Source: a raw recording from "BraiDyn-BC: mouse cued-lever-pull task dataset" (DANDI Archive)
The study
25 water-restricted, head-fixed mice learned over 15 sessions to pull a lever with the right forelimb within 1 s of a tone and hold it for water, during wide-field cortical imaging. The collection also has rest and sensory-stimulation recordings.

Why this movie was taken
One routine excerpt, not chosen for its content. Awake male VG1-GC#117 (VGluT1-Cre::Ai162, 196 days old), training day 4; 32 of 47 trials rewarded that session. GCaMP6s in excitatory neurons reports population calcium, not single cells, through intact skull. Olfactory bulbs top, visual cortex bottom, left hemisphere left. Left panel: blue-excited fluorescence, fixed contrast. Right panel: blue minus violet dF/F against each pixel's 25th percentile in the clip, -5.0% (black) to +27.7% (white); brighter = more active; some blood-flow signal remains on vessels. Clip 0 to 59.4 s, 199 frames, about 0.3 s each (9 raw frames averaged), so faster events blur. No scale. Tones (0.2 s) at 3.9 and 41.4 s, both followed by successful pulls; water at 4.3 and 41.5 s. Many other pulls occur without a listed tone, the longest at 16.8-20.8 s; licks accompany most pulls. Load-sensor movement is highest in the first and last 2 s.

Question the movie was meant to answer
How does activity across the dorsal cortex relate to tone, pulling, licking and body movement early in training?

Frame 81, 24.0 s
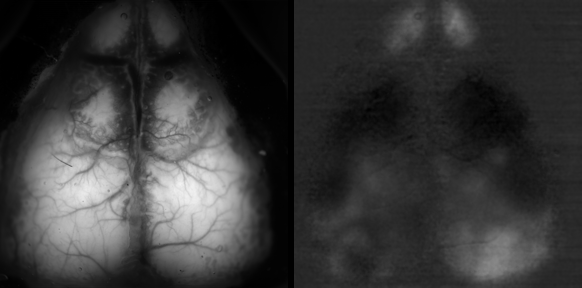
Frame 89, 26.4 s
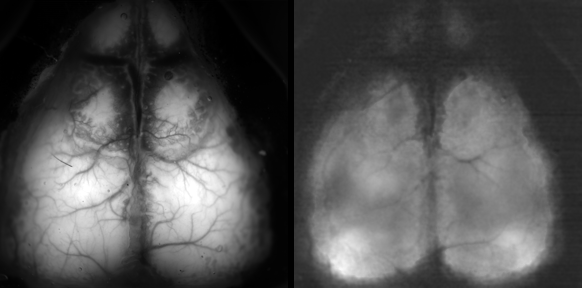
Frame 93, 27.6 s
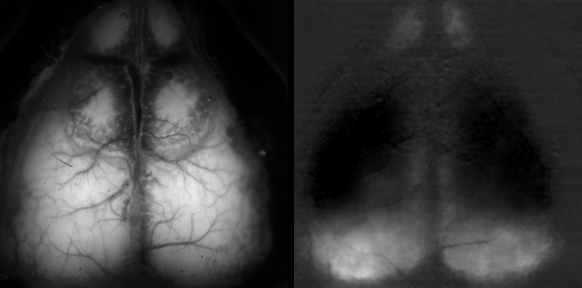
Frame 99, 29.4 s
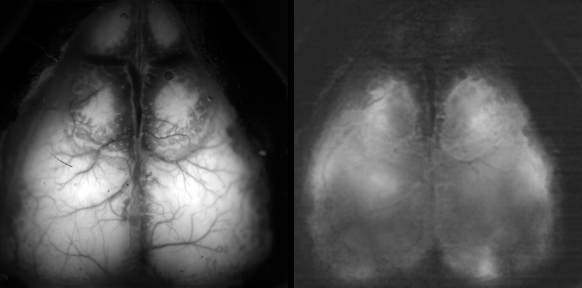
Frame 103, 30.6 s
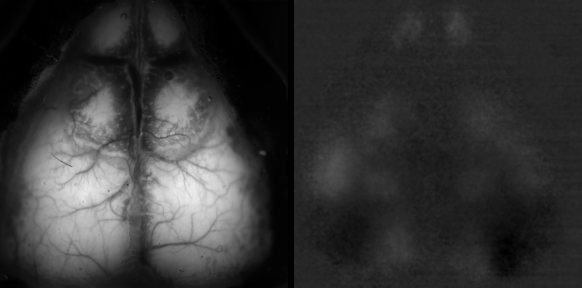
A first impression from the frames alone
The post-bout frontal drop below baseline does not scale with the activation before it. Frames: frontal cortex is only moderately active at 26.4 s, yet it and lateral somatosensory cortex reach the display floor by 27.6 s, 1.2 s after release. At 29.4 s the same areas are brighter, yet at 30.3-30.6 s (1.1-1.4 s after release) frontal cortex stays at or slightly above baseline. Knowledge: activity-driven blood volume should follow the size and timing of preceding activity, so an uncorrected blood signal alone should have given the larger dip after the larger bout. Inference: an active pause in firing or loss of thalamic drive occurs after some bouts only. Several deep dips (24.0, 27.6, 39.3, 54.0 s) coincide with active visual cortex, and visual cortex is mostly low at 30.6 s. Dips at 9.9, 35.4 and 47.4 s occur with little visual activity, so visual drive is not required.

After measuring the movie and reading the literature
Brain dip follows both pulls, just later once
After this mouse lets go of the lever, front-of-brain activity usually dips briefly below its usual low level; the first reader thought one pull had no dip, but it came 0.6 s after the last frame they checked and was about as deep.

Untested first: frontal spiking, thalamic drive and the recorded violet channel were not available, so the cause of the dip is inferred, not shown.

When a mouse finishes pulling and licking, frontal and lateral somatosensory activity falls. The first reader saw one fall below baseline (27.6 s), saw none after a stronger bout (30.3-30.6 s), and inferred a pause that follows only some bouts.

The quoted values are right: frontal signal goes from 10.4% to -3.5%, and from 14.4% to +1.1%. But the second fall continues past the stills, to -3.7% at 31.2 s, with lateral somatosensory cortex at -4.6% at 31.5 s. In 12 of 12 box placements the two troughs differ by 0.9 points or less. The second came 2.0 s after release, the first 1.2 s.

In this clip 11 of 11 separable bouts end in a minimum below -1%, yet a 1.2 s reading finds 7. That reading follows latency (rho 0.78), not peak (0.02). Depth does not follow peak significantly here (rho -0.53, p 0.10), but does weakly across three movies of this mouse (-0.43, p 0.029, uncorrected). No predictor works on held-out bouts. 'Does not scale' is therefore undecided.

Across movies 43 of 58 bouts fall below -1%. The dip exceeds shifted traces in 3 of 3 movies of this mouse (p 0.010, 0.010, 0.031) and 0 of 3 other mice (p 0.068-0.110). The claim is kept to this mouse.

Blood could add to it. The inferred violet trace falls 0.8% and 0.3% at the two troughs, against about 5% in visual cortex. A filter fitted on visual cortex predicts -1.3% and -0.7% where blue falls 4.3% and 4.0%. Against this, regression like the authors' leaves -1.7% and -2.6%, and a 1.5 s filter correlates with depth (rho -0.40). Mostly reduced calcium activity is about 55% likely.

Visual competition is not supported: dips are, if anything, deeper when visual signal is low (rho 0.28, p 0.046, n=56).

Frame averaging cannot produce a 0.8 s latency difference; choosing stills produced the missing dip. The nearest opened paper, the dataset's own, says secondary motor cortex quickly returns to baseline and plots pull-aligned traces, without describing an undershoot. Negative phases around pulls and depression after activation are known.

Conclusion: the selective pause is a sampling error; what is left is a post-bout undershoot in one mouse, cause open.

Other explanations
1. Active pause or loss of thalamic drive after some bouts only (first reader): 26 of 29 bouts in this mouse dip, including both of the pair. The three without are one day-12 bout (-0.9%) and two long runs of pulls in the rest movie. No spiking or thalamic data. About 3%.

2. Residual blood signal as main cause: timing fits; authors-like regression halves the first dip; filter correlation -0.40. But a filter fitted on visual cortex predicts under half of the dip, and does not order bouts significantly in any of three movies (rho 0.45, 0.06, 0.09; p 0.17-0.87). The filter assumes visual coupling holds in frontal cortex. About 30% as main cause, 60% as contributor.

3. Baseline choice (25th percentile): sets where zero lies, not the time-locking (-2.9 vs -1.1% for shifted traces). About 10% as sole cause.

4. Trough of a 3-4 s pulling rhythm: not excluded in this clip; at rest the dip follows three bouts with gaps of 5.7-10.2 s. About 20% as sole cause.

5. Competition with visual cortex: rho -0.21, p 0.54 here; +0.28, p 0.046 across 56 bouts, i.e. dips are deeper when visual signal is low, the opposite of competition. About 5%.

6. Motion, clipping, frame error: about 3%.

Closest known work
PMC12307678 (opened, passages), nearest: same dataset, pull-aligned traces; motor and somatosensory cortex return to or stay above baseline; no undershoot described. Left over: a release-timed dip in one mouse.

PMC9671502 (opened, passages): self-initiated lever pulls, wide-field calcium; oscillations 'likely enforced by repetitive and stereotyped recent lever pulls' and a single negative phase before pulls after a 15 s lockout. Same kind of pull-linked negative phase; differs: before the pull, no haemodynamic correction.

PMC11002944 (opened, abstract and introduction passages): neuronal depression after activation in Thy1-GCaMP6s visual cortex, oxyhaemoglobin still raised. Same order; differs: microstimulation, visual cortex.

PMC12119086 (opened, passages): percent-scale haemodynamic occlusion of GFP at locomotion onset and visual stimuli; keeps rival 2 open.

PMC5604087 (opened, passages): epileptiform events in some GCaMP6 lines, none in Slc17a7-Cre;Ai95; Ai162 not found in passages.

PMC8285666 (search abstract only): orofacial sensorimotor reduction in delayed licking; before, not after, the movement.

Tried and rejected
Cannot be run: true violet channel, whole-session regression, frontal spiking, thalamic activity. Reward not tested: too few rewarded bouts.

Rejected: repeated frames (smallest frame difference 1.8 grey levels); motion and clipping; visual competition; bout integral as predictor. Two long runs of pulls in the rest movie were left out of the pooled n=27 and n=56 tests in a check and the shift test; they are included in a check's counts and shift tests, which weakened this mouse from 26/27 to 26/29 and the rest movie to p=0.031. A check failed on a typing error.

Limits: the violet trace is 8-bit, inferred, and useless in dim pixels (skull ROI); windows end before the next pull, so some troughs may be cut short; the 2 s gap rule selects bouts. Averaging 9 raw frames (0.3 s) blurs trough times by about one frame but cannot make a 0.8 s latency difference. The still excerpt, not the movie, produced the apparent missing dip. The percentile baseline sets zero and a weight-1 subtraction could leave part of the dip.

